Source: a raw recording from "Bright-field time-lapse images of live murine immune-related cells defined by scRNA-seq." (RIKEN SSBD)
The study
The depositors filmed single live mouse cells in bright field, then isolated each with an automated cell picker and profiled it by single-cell RNA sequencing, which gave its type. One set covers three cell lines (T cell, leukemia, hematopoietic progenitor); the other covers primary blood CD4+ T, CD8+ T and B cells.

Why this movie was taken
It is one of many recordings in a collection linking the appearance of live cells to their sequenced type, and was not chosen for a particular event. This cell was assigned to the leukemia line; the three lines were imaged as a mixture (inferred from the file name). No treatment, stimulus or control is recorded; medium, temperature and substrate are unknown. Greyscale transmitted light, Nikon Ti2-E, 20x objective, one focal plane; brightness is optical contrast and depends on focus, not a reporter. 30 frames, 1 min apart, 0 to 29 min. The field is a 32 x 32 µm crop, enlarged 4x (0.08 µm per pixel as shown), with fixed contrast and no frames dropped or averaged. The crop appears re-centred on the cell in each frame (inferred), so travel cannot be read and neighbours or debris may shift. Other cells in view are of unknown type.

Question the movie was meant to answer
What do the shape, outline and internal texture of this cell look like over 29 minutes, and do they change?

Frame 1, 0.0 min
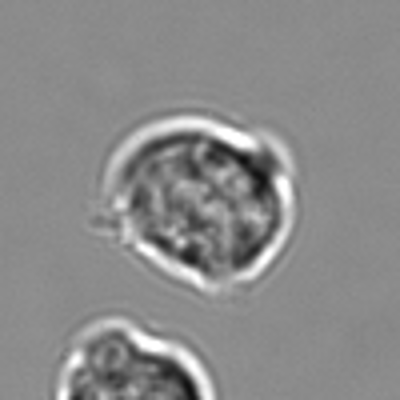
This cell, assigned by sequencing to a mouse leukemia line, appears alive and structurally intact, with a surface that is not at rest. Leukemia cells of this kind usually grow unattached, and their shape is set by a thin actomyosin cortex under the plasma membrane. Where the cortex contracts, the cell stiffens and rounds. Where it weakens or detaches, internal pressure pushes out a bleb, and where actin polymerises, the membrane extends as a ruffle or thin process. The recording asks how far this balance alters shape and texture over half an hour without a recorded stimulus.

The cell is about 12 to 14 µm across, and its continuous, strongly refracting edge suggests an intact membrane. It is not a smooth sphere: one flank is flattened, a low, paler lobe bulges at one shoulder, and a fine process about 2 µm long projects from the opposite side. The lobe could be a bleb or a small lamellar protrusion, and the process a filopodium, a retraction fibre or attached debris; only their dynamics could tell. The grainy interior probably reflects organelles, vesicles and an uneven nucleus, but no nuclear border can be drawn in this unlabelled focal plane. The neighbouring cell also carries a rounded lobe, so an irregular surface is not unique to this cell.

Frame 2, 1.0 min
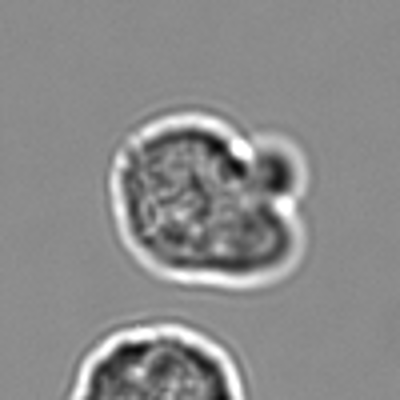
The cell now shows a rounded knob at the shoulder that carried the low lobe, either because cytoplasm pushed out there or because a knob already present turned into profile. The lobe's pale rim lay outside the body's own edge, as expected of a knob partly overlapping the body, and the internal texture has rearranged within the minute, so some rolling is likely. The knob is a smooth dome about 4 to 5 µm wide, set off by a sharp notch on each side and lacking the body's coarse granules. A pressure-filled bleb would look like this and, in other cells, expands in 10–30 s (PMC4632591), too fast for one-minute sampling. A pre-formed rear knob, or uropod, of the kind polarised leukemia cells can carry (PMC7010256) would look much the same. A dense body 1–2 µm wide sits just inside the neck, about 3 µm from the knob's centre.

The rest of the surface has also reshaped: the flattened flank is rounder, and the body bulges beside the knob. The fine process is no longer visible; it may have retracted, detached or left focus. The neighbour's lobe has also flattened into its outline, so its surface is similarly changeable.

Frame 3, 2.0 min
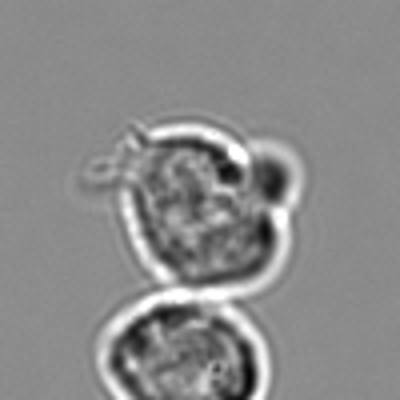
The cell has added a second, different kind of protrusion on the flank opposite the knob, so its surface is now active there. A loop-shaped process about 3 µm long and a shorter spike emerge from a patch where the rim showed a small break a minute earlier. They are pale and lack the strong refracting edge, which suggests thin membrane, probably actin-driven ruffles or filopodia rather than pressure-filled blebs. The fine process seen at the start also projected opposite the lobe, so this region may protrude repeatedly.

The knob persists at similar size with the dense body still inside its neck, although the notch on one side is shallower because the adjacent body bulge has withdrawn. In other cells a bleb is drawn back over 1–2 min after it stops expanding (PMC4632591), so this is either a slow bleb or a longer-lived knob. Ruffles opposite a rounded knob could mean front–rear polarity, but that is a guess.

The neighbour now touches the cell, or overlaps it in projection, and the body tapers toward it. Re-centring hides which moved, and adhesion is untested.

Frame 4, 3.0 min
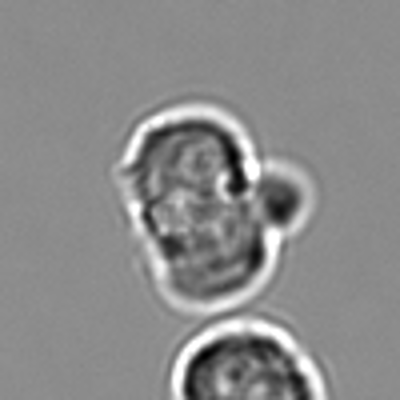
The cell has withdrawn its ruffle-like processes and stretched into an oblong, so its surface activity has moved from a small patch to the whole body. The loop and spike have shrunk within a minute to a short pointed nub, a speed that fits actin-supported membrane being disassembled or pulled back, though tilting out of focus could also hide it. The body has lengthened from about 13 to 16–17 µm and narrowed slightly. Its end toward the neighbour now bulges out as a broad, rounded lobe with fewer granules than the middle, while the flank opposite the knob is flattened and slightly indented. This suggests cortical contraction around the middle pushing cytoplasm toward a softer end, but a rolling, non-spherical cell could look similar.

The knob keeps its size and notched base, with the dense body still beside the neck, which strengthens the view that it is slow to change or stabilised. The neighbour lies less than 1 µm away: the two rims are separate again but almost touch, so a very fine tether or continued contact out of focus cannot be excluded.

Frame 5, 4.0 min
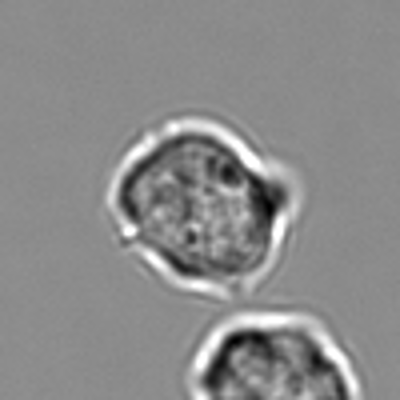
The cell is rounding up and showing less of its knob, so its cortex seems to be under more even tension while the knob is either being drawn in or tipping out of profile. The dome that stood about 4 µm proud is now a low bump about 2 µm high, with a pale rim outside the darker edge of the body. In other cells, actin and myosin reassemble under a bleb's membrane and drag it inward over 1–2 min (PMC4632591), which would fit. A knob tilting over the body would look the same, and the dense body that sat beside the neck also lies in a new place relative to the rim, which favours some turning.

The lobe facing the neighbour has been withdrawn, shortening the body from about 17 to 14 µm, and granules now spread more evenly through it. The rim there has a small gap with a pale spur pointing toward the neighbour, possibly a fold or a retraction fibre left by the recent closeness, and a compact bright knot marks the opposite flank. The neighbour's angular outline shows that it is still reshaping too.

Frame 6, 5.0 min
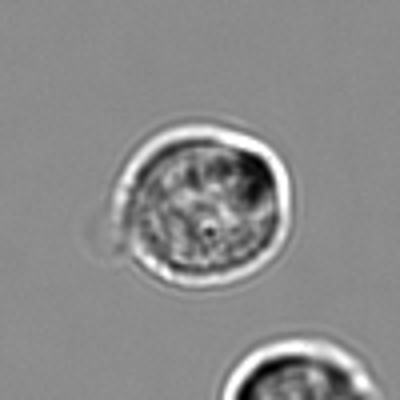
The cell is now nearly round, so cortical tension appears to have become more even around the body, and its knob is no longer in profile. The low bump, its notches, the rim gap and the spur facing the neighbour are gone, leaving a smooth outline about 13 by 14 µm. A dark patch about 3 µm across lies just inside the rim where the knob and its dense body had been. It is larger than the dense body alone and similar in size to the knob's dark core. A knob rolled above or below the body would look like this; so could returned cytoplasm or organelles gathered after retraction. Loss of the knob is therefore not shown.

The opposite flank is still active: a very faint, veil-like fringe about 3 µm wide extends near the previous bright knot, where the rim is weaker. Its low contrast suggests a thin membrane sheet, probably an actin-supported ruffle, and its location strengthens the idea of a repeatedly protruding region. The neighbour has also become rounder, and the gap between the cells has widened.

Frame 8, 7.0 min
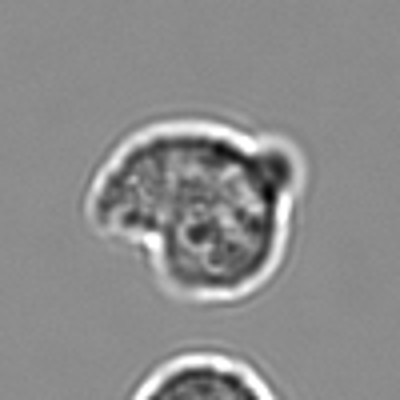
The cell has lost its even cortical tension within two minutes, growing a large lobe on its ruffling flank and showing its knob again at the opposite shoulder. At 6 min the body was angular, with straightened edges, and the faint veil had given way to a short, ragged process. By 7 min a lobe about 6 µm long fills that flank, separated from the body by a sharp one-sided cleft. Granules extend into the lobe, so bulk cytoplasm has entered it, unlike the clear knob. Here thin membrane came first and the cytoplasm-filled lobe followed. Actin-driven protrusion and contraction at the cleft could both contribute. With the cleft on one side only, there is no good sign of division.

The knob, about 4 µm wide, emerges where the dark patch lay at 5 and 6 min. It probably rolled back into profile, although a weak cortex blebbing twice at one site would look similar.

A dark, bright-rimmed body near the centre, perhaps a vacuole or droplet, looks larger and loses its bright ring at 7 min, so focus probably accounts for part of this.

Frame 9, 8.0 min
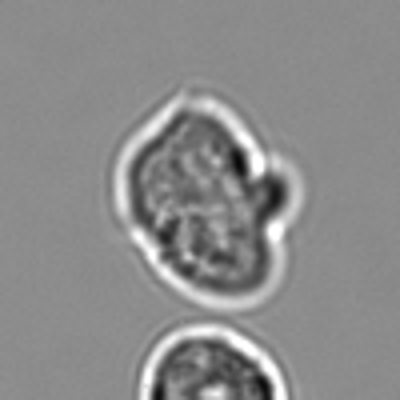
The cell has opened out the cleft beside its large lobe and stretched into an oblong, so the deep fold was a transient contraction or bend. Within a minute that flank has become nearly straight and the lobe has merged with the body, further weakening the case for division. The body now measures about 16–17 µm along its long axis. Its end away from the neighbour tapers into a lobe with few granules, while dark granules crowd along the former cleft. Cortical contraction moving cytoplasm lengthwise could explain both, though the knob has swung about 20° around the body, so the cell has probably also turned or bent.

The knob persists at about 4–5 µm, with bulging shoulders and sharper notches on both sides. Its base therefore looks more constricted, either by intact cortex or simply because the bulges rise around it.

The vacuole-like body can no longer be identified, so its apparent growth was probably focus or orientation. The neighbour lies close again, without clear contact.

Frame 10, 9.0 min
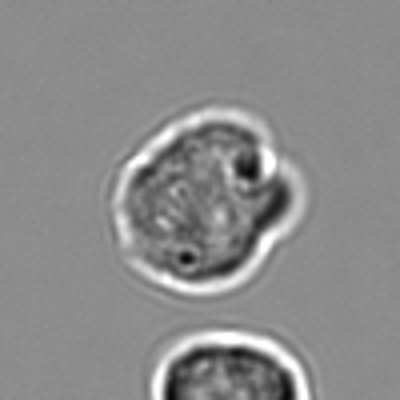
The cell has rounded up again within a minute, drawing in its tapered end and returning from an oblong to a body about 14 µm across. Cortical tension probably evened out along the long axis, as it seemed to at 4–5 min, so elongation and rounding look like repeated, reversible swings rather than steady polarisation. The granules crowded along the former cleft have dispersed, which fits cytoplasm flowing back, although turning of the cell could contribute.

The knob has lost its narrow neck on one side only. The notch nearer the neighbour has opened into a shallow slope, whereas the other remains sharp, with a body bulge beside it. Inside that bulge a dense body 1.5 µm wide lies about 3.5 µm from the knob's centre, with a curved line running inward, much as a dense body lay beside the neck at 1–3 min. A tilted knob, a local swelling of the body or partial retraction could each open one notch.

A compact dark spot about 1 µm wide now stands out near the flank facing the neighbour; it may be a vesicle or droplet brought into focus, not necessarily newly formed.

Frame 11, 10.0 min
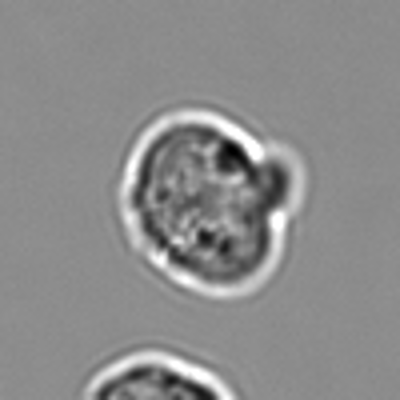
The cell has kept its knob and again shows a neck on both sides. The shallow slope on the neighbour's side is once more a sharp notch, because the body has swelled beside it, while the bulge on the knob's other side has flattened. The dome itself remains about 4–5 µm wide, and the dense body is still near that other side. Cytoplasm pushed from one shoulder to the other by shifting cortical contraction would fit, but so would a tilt of the whole cell, and the knob's paler rim suggests that its height relative to focus has changed.

The body is slightly oblong again, about 15 by 12 µm, with flattened flanks facing each other and a small break in the rim on the flank opposite the knob, where ruffles appeared earlier; no process extends from it now. Two dark spots replace the single one near the neighbour-facing flank. They may be vesicles or droplets entering focus, and vesicle division cannot be inferred. The gap to the neighbour has widened.

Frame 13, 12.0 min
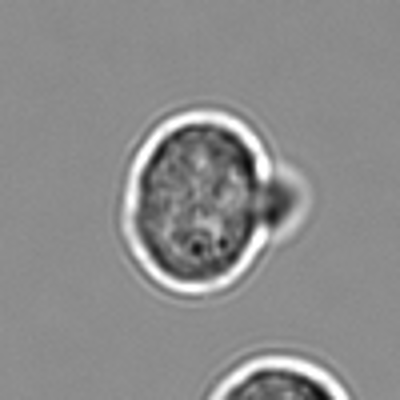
The cell has smoothed and rounded almost its whole surface while keeping the knob, so body-wide and local cortical control seem to be separate. At 11 min the body was angular: a bright fold had formed on the flank opposite the knob, at the earlier rim break, and a pale lobe pushed toward the neighbour. Within another minute both are gone, leaving an even oval about 15 by 12 µm. Renewed, more uniform cortical tension would explain this, although turning could hide part of the fold.

The knob has changed from a dome to a blunt cone with a faint edge, and the opening at its base has narrowed from about 5 to 4 µm. Its base may be tightening, or it may have tilted out of focus; its contents still appear continuous with the body. It has now been in view since 7 min, longer than the 1–2 min over which blebs are usually drawn back in other cells (PMC4632591), so a long-lived knob is more likely than a single ordinary bleb.

The two dark spots are again distinct, supporting persistent vesicles or droplets.

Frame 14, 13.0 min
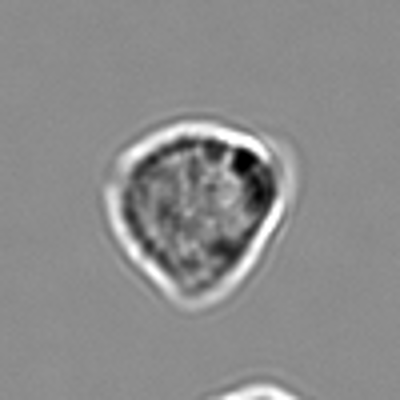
The cell has changed within a minute from an even oval to a rounded wedge, and its knob has tipped almost out of profile, so the smooth state at 12 min was brief. Straight flanks converge on a blunt tip toward the neighbour, which suggests cortical tension or stiffness along those sides, with softer membrane at the corners. The body has widened from about 11–12 to 14 µm, more than the small knob's contents could supply, so the whole cell must have reshaped, turned or flattened.

A faint, pale rim still stands outside the body's edge at the knob's shoulder, and the body's own bright edge runs partly beneath it, as expected of a knob lying above or below the body and out of focus. Dense patches, together about 3 µm across, lie just inside. They resemble the dark area seen there at 5–6 min and probably combine the overlapping knob with the dense body that was beside its neck at 10–11 min. Partial retraction remains possible.

The opposite flank again has a small rim break, without a clear process. The two compact spots can no longer be identified, consistent with turning or a focus change.

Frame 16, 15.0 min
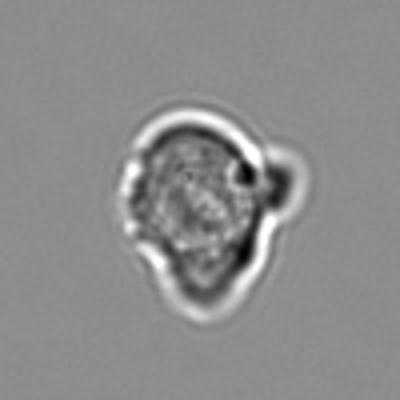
The cell has re-exposed its shoulder knob and then squeezed out a broad lobe at the end of the body away from it. By 14 min the wedge had rounded to about 14 by 12 µm and the knob projected again, with the same pale rim. This return at one shoulder favours a lasting knob that tilts in and out of view, though repeated blebbing at a weak site remains possible. A compact dense patch stays inside the body beside the neck while the knob is out, so it is probably a separate structure.

Within the next minute the body lengthened to about 16–17 µm, with a waist on both flanks and a blunt, sparsely granular lobe. Cortical contraction at the waist could drive this; the rounder part may hold the nucleus, which resists squeezing. The unequal parts and the earlier reversals give little support for division.

A fine straight spike on the ruffling flank lasted one frame, leaving a beaded, broken rim, probably small folds. The neighbour has left view.

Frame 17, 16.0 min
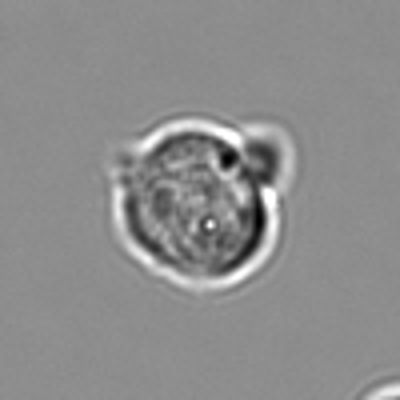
The cell has drawn its broad end lobe back in and rounded up within a minute, so the waist was another reversible squeeze, which weakens the case for division further. The body shortened from about 17 to 14 µm and widened from about 12 to 13 µm, as expected if cytoplasm flowed back when contraction at the waist relaxed or tension rose at the tip. The knob and the ruffling flank both now sit farther from the lost lobe. In-plane rolling would carry opposite flanks in opposite directions, so it cannot by itself explain this, although tilt remains possible.

The knob stayed out, about 4 µm wide, with the dense patch still beside its neck. Their shared persistence through this reshaping supports a lasting, separate pair of structures. On the opposite flank the beaded rim has become a gap with a faint, short fringe, probably renewed ruffling.

A bright, dark-ringed spot in the body is probably a vesicle or droplet entering focus.

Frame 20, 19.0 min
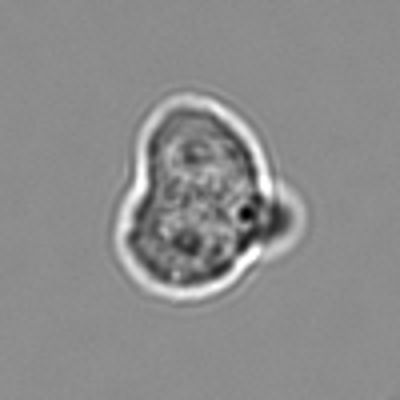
The cell has followed brief activity on its ruffling flank with another whole-body squeeze. That flank first sent out a pair of roughly parallel processes, about 3 µm long by 17 min, confirming that the earlier fringe was renewed protrusion. By 18 min only a short spur remained, farther from the end that would bulge next, and by 19 min it was gone. Such turnover fits thin actin-supported membrane.

In the last minute the nearly round body lengthened to about 16 µm, with a broad lobe between the knob and the ruffling flank. This is a different end from the one that bulged at 15 min, so contraction seems not to keep one fixed axis. A dent on only one flank suggests uneven cortical contraction; division remains unsupported.

The knob sank to a low crescent overlapping the rim, then stood out again while swinging about 40° around the body away from the new lobe. Rolling or bending of the body during the squeeze could both do this. A dark spot lay inside the body near the knob at 18 min and beside its neck at 19 min, so it was in focus before the knob re-emerged; tilting of the knob fits, although partial retraction remains possible.

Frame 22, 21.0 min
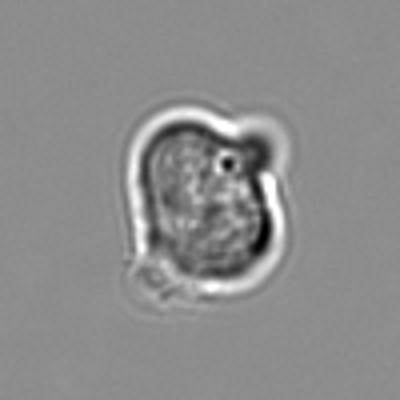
The cell has turned or bent back in the image plane while re-forming its thin membrane protrusions on the flank away from the knob. The knob swung around the body centre by roughly 50°, mostly in the first minute, and the dark spot beside its neck went the same way by about 70° while staying 3–4 µm from the knob. This largely undoes the opposite swing of the 18–19 min squeeze. Rolling of the whole cell would carry both, but so would bending of an elongated body; either way it strengthens the case for a lasting knob and a persistent vesicle or droplet tethered or confined near it. The active flank was quiet at 19 min and stayed at one place from 20 to 21 min, so it cannot be used to confirm the turn.

At 20 min, the active side bulged as a low, soft-edged corner lobe. By 21 min, it bore a pale loop and short folds reaching about 3 µm, with a broken rim. Cytoplasm may have pushed out first, before actin-driven ruffling, but focus could mimic that order. The broad end lobe shortened again (body 17 to 15 µm), another reversible squeeze. A dense crescent now lines one flank, either crowded organelles or a steeper edge.

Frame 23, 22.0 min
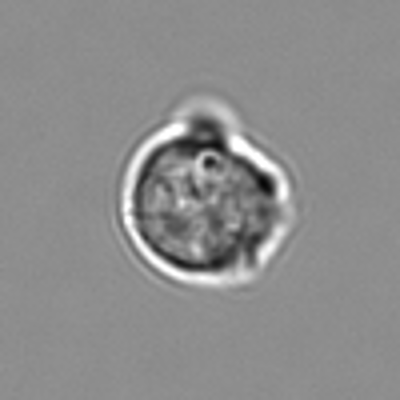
The cell has rolled by roughly 45–50° in the image plane while drawing in its loops and rounding up from about 15 by 12 µm to about 13 µm across. The knob and the dense flank crescent, now a compact patch, swung together by similar angles. This joint movement supports whole-cell rolling and makes the patch more likely to be real crowded material or a fixed fold than a passing steep edge. The ringed spot turned less around the body centre but stayed about 3 µm from the knob, so it is probably confined near the neck with some freedom to move.

The 3 µm loops have given way to a short cleft and a faint rim gap bounding a low, angular corner. This site lies about 80° farther round than the loops did, more than the knob turned, and no longer directly opposite it. Rolling alone does not explain that, so the old folds were probably pulled back or hidden by tilt while a neighbouring stretch of membrane became active. The far side is now one smooth arc, as expected if cortical tension evened out there but not at the active site.

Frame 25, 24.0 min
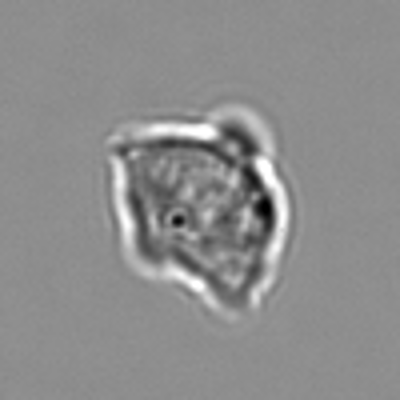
The cell has gone from nearly round to sharply angular in two minutes, apparently through uneven cortical pulling rather than another simple end-to-end squeeze. By 23 min it had widened from about 13 to 15 µm, with straight flanks, and the ruffling flank's cleft and rim gap had given way to one small fold opposite the knob. A minute later it had two drawn-out corners about 17 µm apart, with an indented flank between them, roughly where the fold would lie after the cell's slight turn. Contraction at the fold, actin pushing at the corners, or brief anchoring of the tips could each do this. One tip is fine and faint, the other blunt with a broken rim.

The knob and dense patch swung the same way in the last minute, by about 30° and 40°, but the ringed spot moved the other way, ending about 8 µm from the knob instead of 3–4 µm. If it is the same vesicle or droplet, the earlier idea that it is tethered near the neck looks wrong; flowing cytoplasm or transport could have carried it, though rolling about the knob's own axis may contribute.

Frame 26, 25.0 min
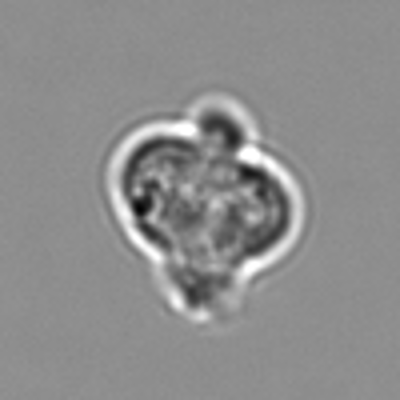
The cell has released its corner-to-corner stretch within a minute and concentrated its protrusion opposite the knob. The fine tip and indented flank are gone, replaced by two full, smooth shoulders across a body about 15 µm wide, as expected if uneven pulling eased and cytoplasm refilled the sides. If the fine tip was anchored, it left no visible tether.

A lobe about 7 µm wide and 4–5 µm long now stands opposite the knob. It may be the blunt corner reshaped, but allowing for the knob's turn of about 20° it lies nearer the former indented flank, so fresh outflow there is also possible. Granules fill it, so cytoplasm has entered, yet its rim is broken and partly veil-like. This suggests pressure-driven bulging and thin actin-supported ruffling on the same flank. Contraction at its base could help, but the unequal parts still do not suggest division.

The knob projects farther between the swollen shoulders and has a clearer neck, partly because its surroundings rose. The ringed spot is no longer recognisable, and a dense patch now lies at the flank across from the previous one. It could be that spot moved about 3 µm, or the old patch turned around by rolling, so last minute's inference of intracellular transport remains unsettled.

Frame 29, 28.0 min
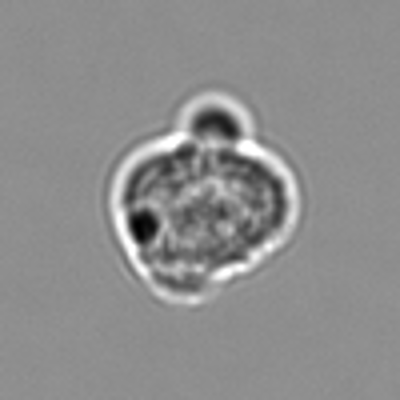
The cell has replaced its broad lobe with a slender process, withdrawn that too, and then raised a smaller lobe on the same active flank. By 26 min the lobe had emptied back into a wedge-shaped body, leaving a straight process about 5 µm long beside a faint fringe. Its speed and thinness suggest folded or actin-supported membrane, although a retraction fibre is possible. A minute later it was gone and the body had stretched to a 16 µm oval. By 28 min the body was rounder, with a low lobe 5–6 µm wide beside a ruffled rim, probably fresh cytoplasm pushing out. Each state lasted about a minute, while the flank itself stayed opposite the knob.

The knob kept its place and neck throughout, so it now looks like a stable part of this cell's surface. The dense patch also stayed on its flank, 8–10 µm from the knob, and became larger and darker, to about 2 µm. Granules gathering or merging could explain this, but so could focus. Granules also appeared inside the neck, so the ringed spot's identity remains unsettled.

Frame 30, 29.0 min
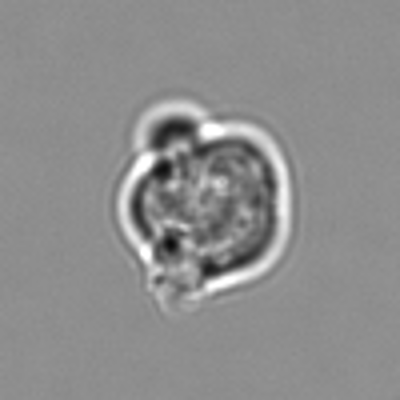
The cell has turned its bulging lobe into thin, folded membrane on the same active flank while rounding the rest of its body. The rimmed, granular lobe of a minute ago is now a ragged, pale outgrowth about 4 µm wide, without a strong refracting edge. Cytoplasm probably drained back as actin-supported ruffles took over, the same bulge-then-ruffle order seen at 20–21 min, although at 6–7 min a ragged process came before the lobe. Much of the beaded rim beside it is now a smooth arc, suggesting tension evened out there.

The knob and flank patch swung the same way by about 30°, but the active flank did not follow. Rolling alone is therefore insufficient; the body's swelling on one side probably contributed. The patch looks smaller and now lies near the ruffle's base, so its earlier growth may have been focus.

A second dark body stands clear about 3 µm from the knob, where the ringed spot used to lie. Several dark bodies have come and gone from focus, so it may or may not be that spot, and the displacement seen at 24 min remains unexplained. The cell ends the recording still reshaping, with its knob retained and its rim otherwise continuous.

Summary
The cell, assigned by sequencing to the leukemia line, stayed intact while reshaping continually. A contractile actomyosin cortex working against internal pressure, plus local actin assembly, would explain this, although neither was labelled. Three behaviours overlapped.

- Body: it swung between round (about 13–14 µm; 5, 16–17 and 22 min) and elongated (16–18 µm; 3, 8, 15, 19 and 24 min), usually reversing within one or two minutes. The axis varied and no division followed.
- Shoulder knob: a 4–5 µm dome was in profile at 1–3 min, 7–12 min and 14–29 min, though low around 17–18 min. When it left profile, at 5–6 and 13 min, a dark patch of similar size lay inside the rim at the same shoulder, and at 13 min its pale rim still showed. A lasting knob that tilts over the body fits this better than blebs, which in other cells expand in 10–30 s and retract in 1–2 min (PMC4632591). Repeated blebbing at one site is not excluded.
- Opposite flank: thin processes, veils and ruffles came and went (0, 2, 5, 17, 21, 26 and 29 min), sometimes alternating with granule-filled lobes.

From 18 min, the knob and nearby features swung around the body by 30–50° at a time, sometimes together, so the cell probably rolled; bending of the body also contributed.

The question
Partly answered. Shape and outline clearly change. The cell has a strongly refracting rim, nearly smooth at 5 min, oval with a knob at 12 min, and broken by folded membrane on the active flank at 21 and 29 min. These changes fluctuate, with no steady trend in projected area or elongation.

Texture is answered less well. The interior stays granular and compact dark spots stand out at 12, 21 and 29 min, but one focal plane cannot separate moving organelles from rolling or focus change. No nuclear border can be drawn. In other recordings of the set, two of three further leukemia cells carried a similar lasting knob with ruffles on the far side and the third stayed round and smooth; one T cell and one progenitor cell had no lasting knob. These few cells cannot show which features distinguish the line.

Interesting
1. Lasting polarity. The knob and ruffling flank stayed roughly on opposite sides, though less exactly at 22, 26 and 29 min. This could be a front–rear axis with a uropod-like knob; some leukemia cells polarise this way without a stimulus (PMC7010256). Confidence: moderate for the arrangement, helped by the two similar cells; low for the uropod. Test: image F-actin, myosin II, ezrin and the centrosome live in 3D, and track travel in uncropped fields.

2. Bulges and ruffles share a flank. A lobe gave way to thin folds or processes at 20–21, 25–26 and 28–29 min, but a ragged process preceded a lobe at 6–7 min. Pressure might detach membrane before actin refills it, or ruffling might weaken the cortex first. Confidence: low, with few examples and one-minute sampling. Test: film membrane and F-actin every few seconds, inhibiting myosin II or Arp2/3.

3. Dark body near the knob. A dense body lay inside the neck, about 3–4 µm from the knob's centre, at 1–3, 9, 15–16, 19–23 and 29 min. It could be a lysosome cluster, lipid droplet or other crowded organelles; endo-lysosomes gather at the uropod of migrating T cells (PMC13503823). Confidence: moderate that something dense is often there, low that it is one object. Test: lysosome and lipid dyes with z-stacks, tracking it relative to the knob.

